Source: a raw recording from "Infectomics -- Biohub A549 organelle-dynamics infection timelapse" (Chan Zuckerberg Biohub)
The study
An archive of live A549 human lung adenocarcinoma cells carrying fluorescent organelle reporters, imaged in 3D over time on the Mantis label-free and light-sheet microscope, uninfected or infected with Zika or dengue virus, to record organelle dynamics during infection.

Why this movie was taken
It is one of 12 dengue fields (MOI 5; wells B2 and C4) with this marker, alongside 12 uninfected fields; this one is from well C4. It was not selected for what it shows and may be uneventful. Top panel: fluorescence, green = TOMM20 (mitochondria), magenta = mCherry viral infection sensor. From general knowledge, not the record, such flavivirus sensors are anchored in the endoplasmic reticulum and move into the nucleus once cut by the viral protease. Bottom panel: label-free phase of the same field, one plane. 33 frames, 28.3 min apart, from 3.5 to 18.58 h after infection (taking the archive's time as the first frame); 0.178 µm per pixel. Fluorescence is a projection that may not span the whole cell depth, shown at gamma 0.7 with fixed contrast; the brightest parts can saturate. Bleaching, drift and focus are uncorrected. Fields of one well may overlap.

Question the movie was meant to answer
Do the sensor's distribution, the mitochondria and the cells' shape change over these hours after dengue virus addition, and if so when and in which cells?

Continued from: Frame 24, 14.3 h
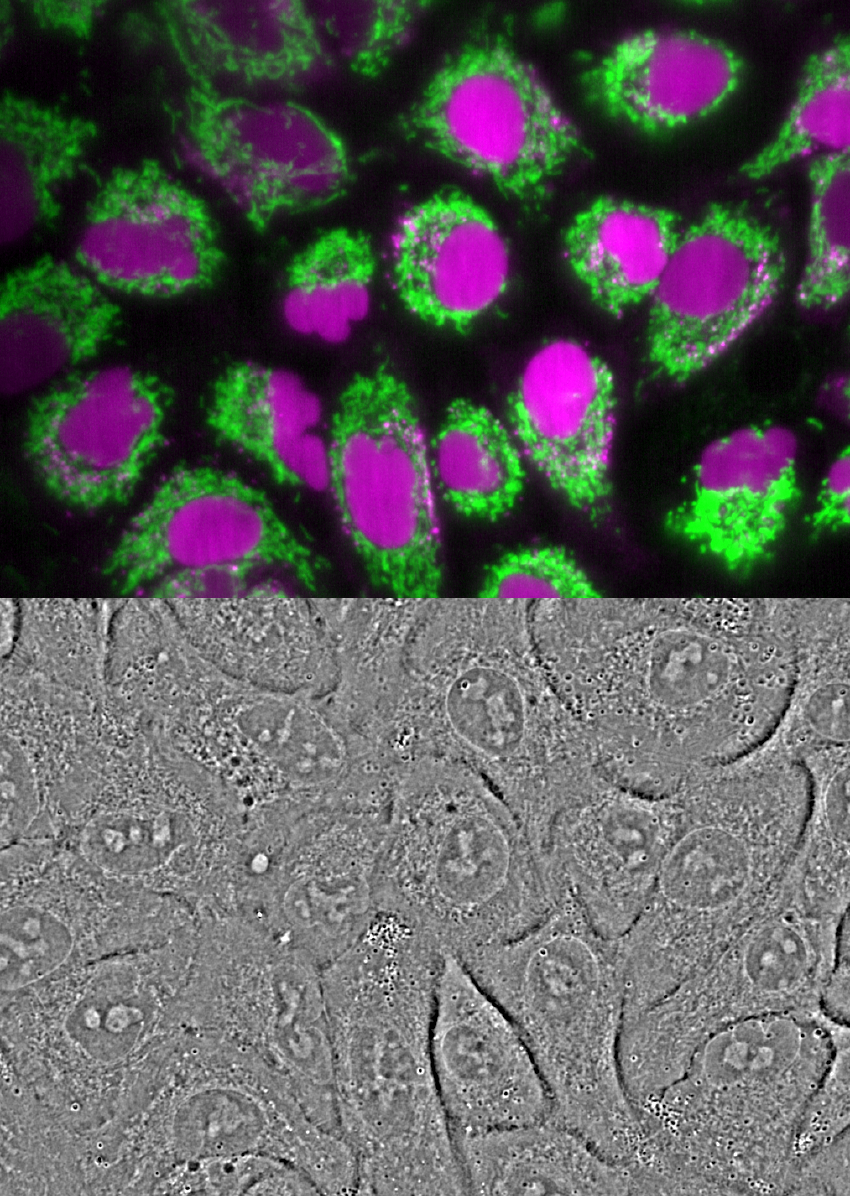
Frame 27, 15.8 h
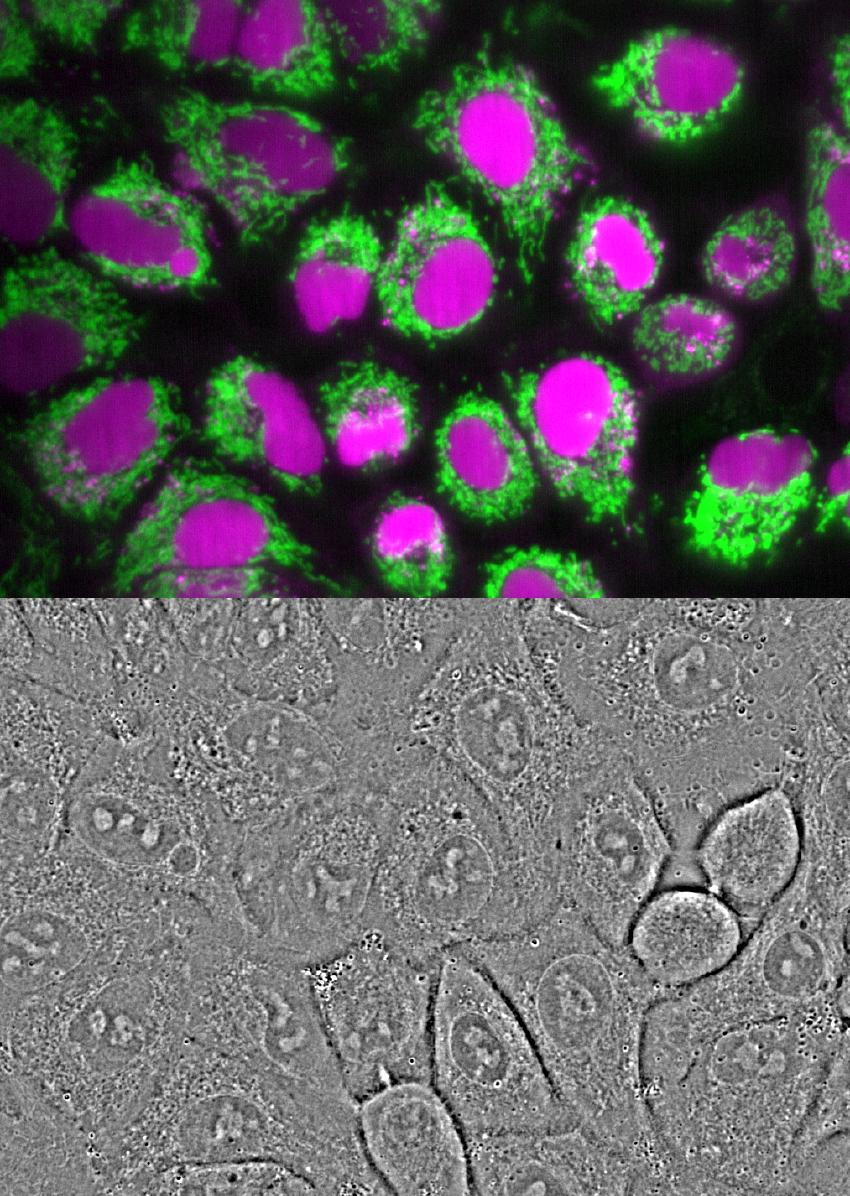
Mitosis dominates this interval, in cells with intermediate as well as high sensor, so probable protease activity has not visibly stopped the cell cycle. The elongated cell left of the small triangular cell loses its nuclear mCherry by 14.8 h as TOMM20 breaks into scattered pieces, then becomes two blebbing daughters by 15.3 h. By 15.8 h both have compact, very mCherry-rich nuclei, so re-import takes about half an hour; the small nuclear volume may help concentrate the existing pool. The big flat cell at the right follows, with its envelope open by 15.3 h and two raised daughters by 15.8 h only beginning nuclear recovery. A blebbing cell at the top edge also gives two nuclei.

The oval cell's lower daughter has a smoother nucleus, while the upper one is still partly lobed, so the lobing eases slowly. The left cell's micronucleus, present since its birth, becomes conspicuous: its mCherry has pulled well ahead of the main nucleus, to about twice as bright. An intact envelope that still imports mCherry would explain this, and no nuclear budding is needed.

The teardrop cell and the lower daughter from 7 h keep gaining nuclear mCherry without dividing, while mitochondria stay networked.

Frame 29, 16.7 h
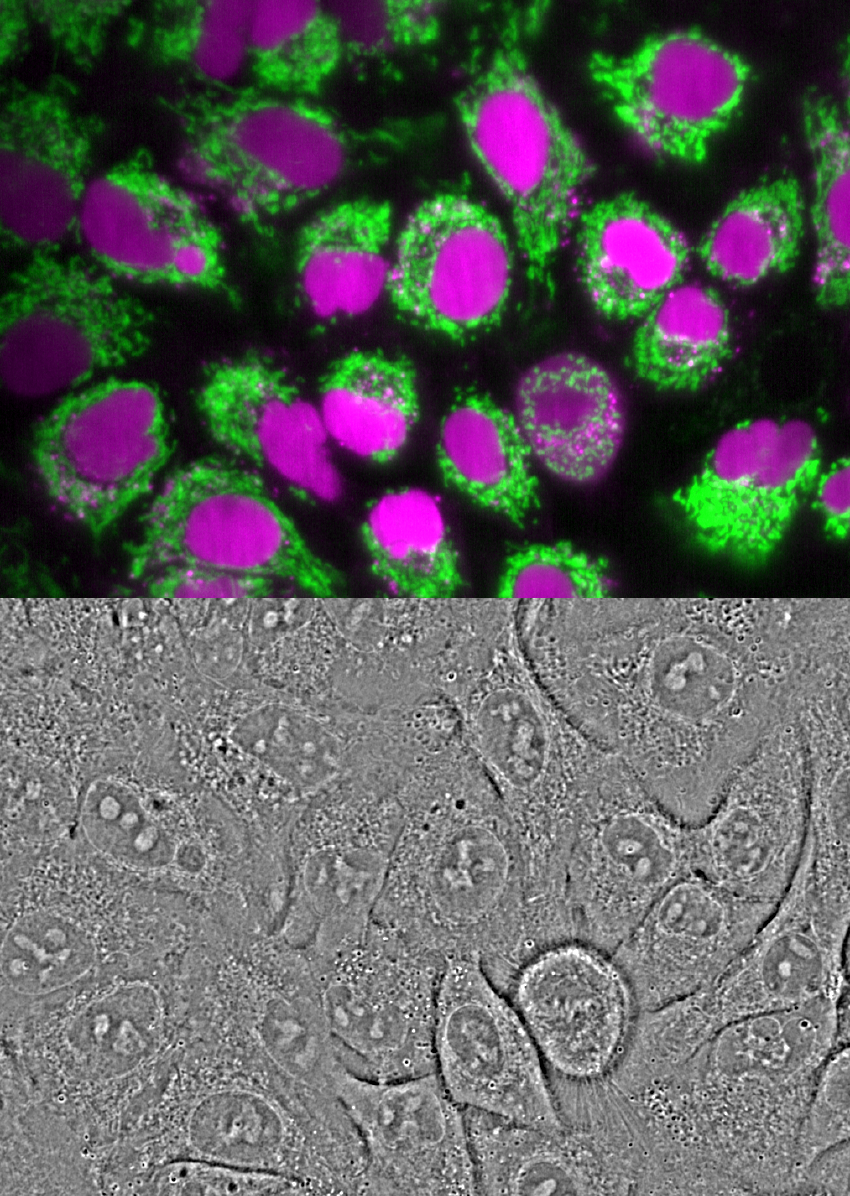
The teardrop cell, which had among the highest nuclear mCherry, now enters mitosis, so strong probable protease activity does not block mitotic entry. It narrows by 16.2 h with its nucleus intact. By 16.7 h it has rounded up on retraction fibres, mCherry has spread through the cytoplasm and TOMM20 marks scattered short pieces around a central zone, probably chromosomes and spindle. This matches envelope breakdown in earlier divisions, and I would not read the nuclear loss as death or falling protease activity, although daughters have yet to appear.

The big flat cell's daughters regain nuclear mCherry by 16.2 h and are flat, with nucleoli and perinuclear mitochondria, by 16.7 h. The elongated cell's daughters also spread. Together their two nuclei now cover slightly more area than the parent nucleus did, yet each is about 60% brighter, or more where the signal saturates. Concentration into small nuclei therefore looks insufficient; continued import or cleavage probably contributes, although these nuclei may still be thicker than the parent's.

The left cell's micronucleus persists, about twice as mCherry-rich as the main nucleus. The upper left cell remains lower than most but has risen to about four times its 11 h level.

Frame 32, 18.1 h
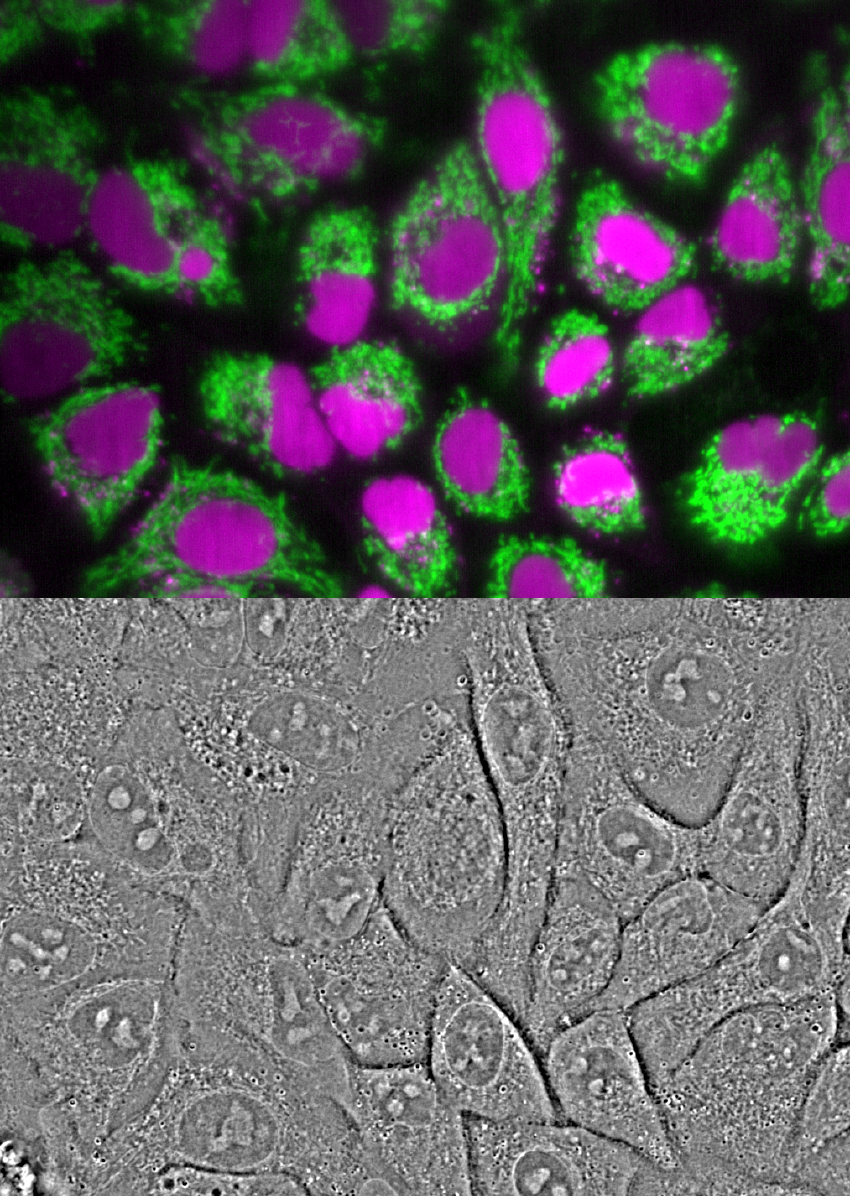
The teardrop cell completes mitosis, confirming that strong probable protease activity blocks neither entry nor exit. By 17.2 h it has become two raised daughters whose small nuclei are already rich in mCherry, so re-import takes less than half an hour after the envelopes re-form. By 18.1 h both are flatter and have nucleoli. TOMM20 goes from scattered pieces to perinuclear networks, as in earlier divisions.

The central round cell is probably next to enter mitosis. Its nucleoli fade by 17.6 h, and by 18.1 h its nuclear outline is lost in phase, nuclear mCherry has dropped by about 40%, and a faint haze fills its cytoplasm. This suggests the envelope is just becoming leaky, although a mCherry-filled zone remains and it has not rounded.

The top centre cell narrows into a spindle with its nucleus intact and mCherry-rich, probably migrating or losing adhesion. The left cell's micronucleus stays separate and brighter than the main nucleus, so its envelope is probably intact. At the lower left corner a blebbing body appears from about 17.2 h, too cut off by the frame to tell division from death. Elsewhere nuclear sensor mostly plateaus, with extranuclear sensor at well under half its early level, so depletion of uncleaved sensor could set the ceiling. Mitochondria stay networked.

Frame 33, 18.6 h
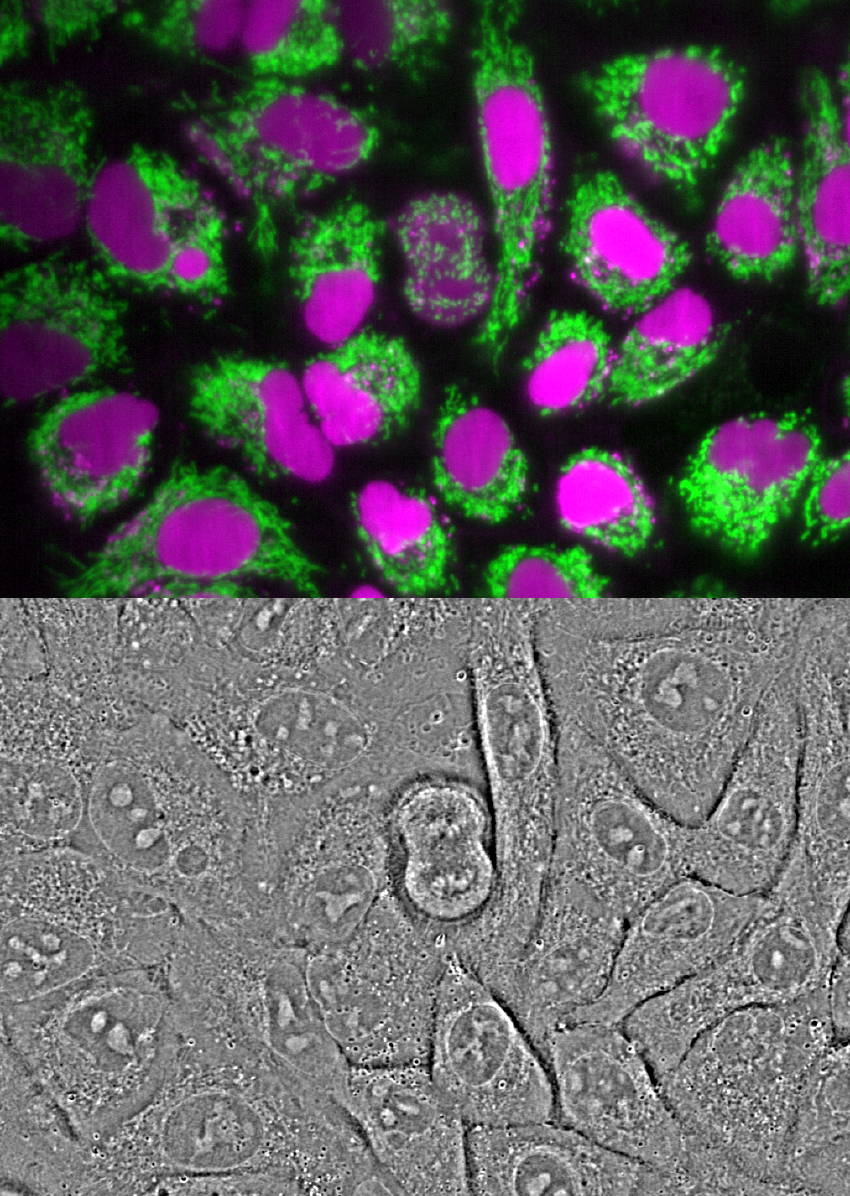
The central round cell has divided, confirming that its envelope was opening at 18.1 h. Within one 28-minute interval it went from flat and leaky to a raised figure-eight with a deep furrow, so anaphase has passed and cytokinesis is under way, probably driven by a contractile actomyosin ring. Its mCherry is still diffuse through both lobes, including the mitochondria-poor zones where the chromosomes probably lie, so nuclear re-import has not visibly begun. TOMM20 marks short, separate pieces shared between both halves, as in earlier divisions.

Elsewhere nuclear mCherry is nearly steady. The upper left cell, the late starter, is still edging up, the two cells at the left edge remain at the uninfected level, and the top centre cell stays spindle-shaped with its mitochondria stretched along it.

Over the record, nuclear sensor rose first in the top centre cell, clearly by about 7 to 8 h, then in most of the sheet from about 8 to 10 h, at different rates. Uninfected nuclei stay at baseline to 18.6 h, so the rise goes with dengue and probably reports viral protease activity. Mitochondria fragmented conspicuously only at mitosis, and I saw no convincing cell death.

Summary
These A549 cells keep a proliferating, motile sheet alive while mCherry from the infection sensor moves into most of their nuclei. The sensor, presumed to be ER-anchored, should release mCherry when dengue NS2B-NS3 cuts it, so nuclear signal probably reports viral translation. It was at baseline at 3.5 h, doubled in the top centre cell by 7.7 h, turned upward in most of the sheet between about 8 and 10 h, and mostly plateaued near 16-18 h at roughly four to eight times baseline, more where it saturates. Meanwhile sensor in the mitochondria-rich cytoplasm fell by more than half, as expected if an existing anchored pool is being cut and used up. A similar reporter in dengue-infected U2OS cells began to translocate at about 8 h and reached half its maximum at about 14 h [PMC9640912].

TOMM20-marked mitochondria remained perinuclear networks in interphase and became short, scattered pieces at mitosis. Cells divided from the first hour of the record to 18.6 h, including cells with strong nuclear sensor. At envelope breakdown mCherry flooded the cytoplasm, then returned to daughter nuclei, often within half an hour, so nuclear loss did not mean falling protease activity. Migrating and spreading cells closed the upper left gap by about 11 h, and I saw no convincing death.

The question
Sensor distribution: yes, it changes clearly; compare 3.5 and 7.7 h with 12.9, 15.8 and 18.6 h. The top centre cell leads by about 1 to 2 h. The large oval, broad, central and most other cells follow in near synchrony from 8 to 10 h but at different rates, the teardrop cell and lower daughter becoming brightest. The upper left cell starts only near 13 h, and two cells at the left edge never leave baseline. Nuclei in two uninfected fields stay at baseline to 18.6 h, and a second dengue field of the same well shows the same shift, so the change goes with dengue. That second field may share cells, and uninfected cells came from a different well.

Mitochondria show no sustained, sensor-linked change: the length of TOMM20 threads in interphase stays level and matches the uninfected fields, though this measure is coarse. Dengue protease impairs mitochondrial fusion in A549 cells by 24 h [PMC4696832], so a later effect is not excluded. Cell shape changes mainly through division, spreading and crowding, and uninfected cells divide too; the top centre cell's late narrowing (about 17-18.6 h) is one unproven exception.

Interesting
1. The left cell's round, mCherry-rich body is probably a micronucleus dating from the cell's birth near 4.4 h. It is separate in phase and fluorescence by 6.3-7.3 h, begins about as bright as the nucleus and ends more than twice as bright. Micronuclei from lagging chromosomes often import poorly and rupture [PMC8080619], so this one seems intact and import-competent. Good confidence in its age, moderate in its identity; DNA and lamin staining, with cGAS, would test it.

2. The elongated and teardrop cells' daughters have some of the brightest nuclei. The elongated cell's two daughter nuclei together match the parent's area yet are at least half again as bright at 16.7 h. Thicker nuclei, efficient re-import or continuing cleavage could explain this. The brightness is clear, but saturation and projection leave the cause uncertain. Integrated 3D intensity through mitosis, with a protease inhibitor or uncleavable sensor, would separate them.

3. Several daughters have lobed or indented nuclei (9.6, 14.3, 15.8 and 18.6 h), some of which later smooth. Uneven envelope reassembly or mitochondrial crowding is possible. An early example comes before that cell's clear sensor rise, so this may be an A549 trait; low confidence in a viral cause. Scoring lamin and histone reporters in uninfected divisions would test it.

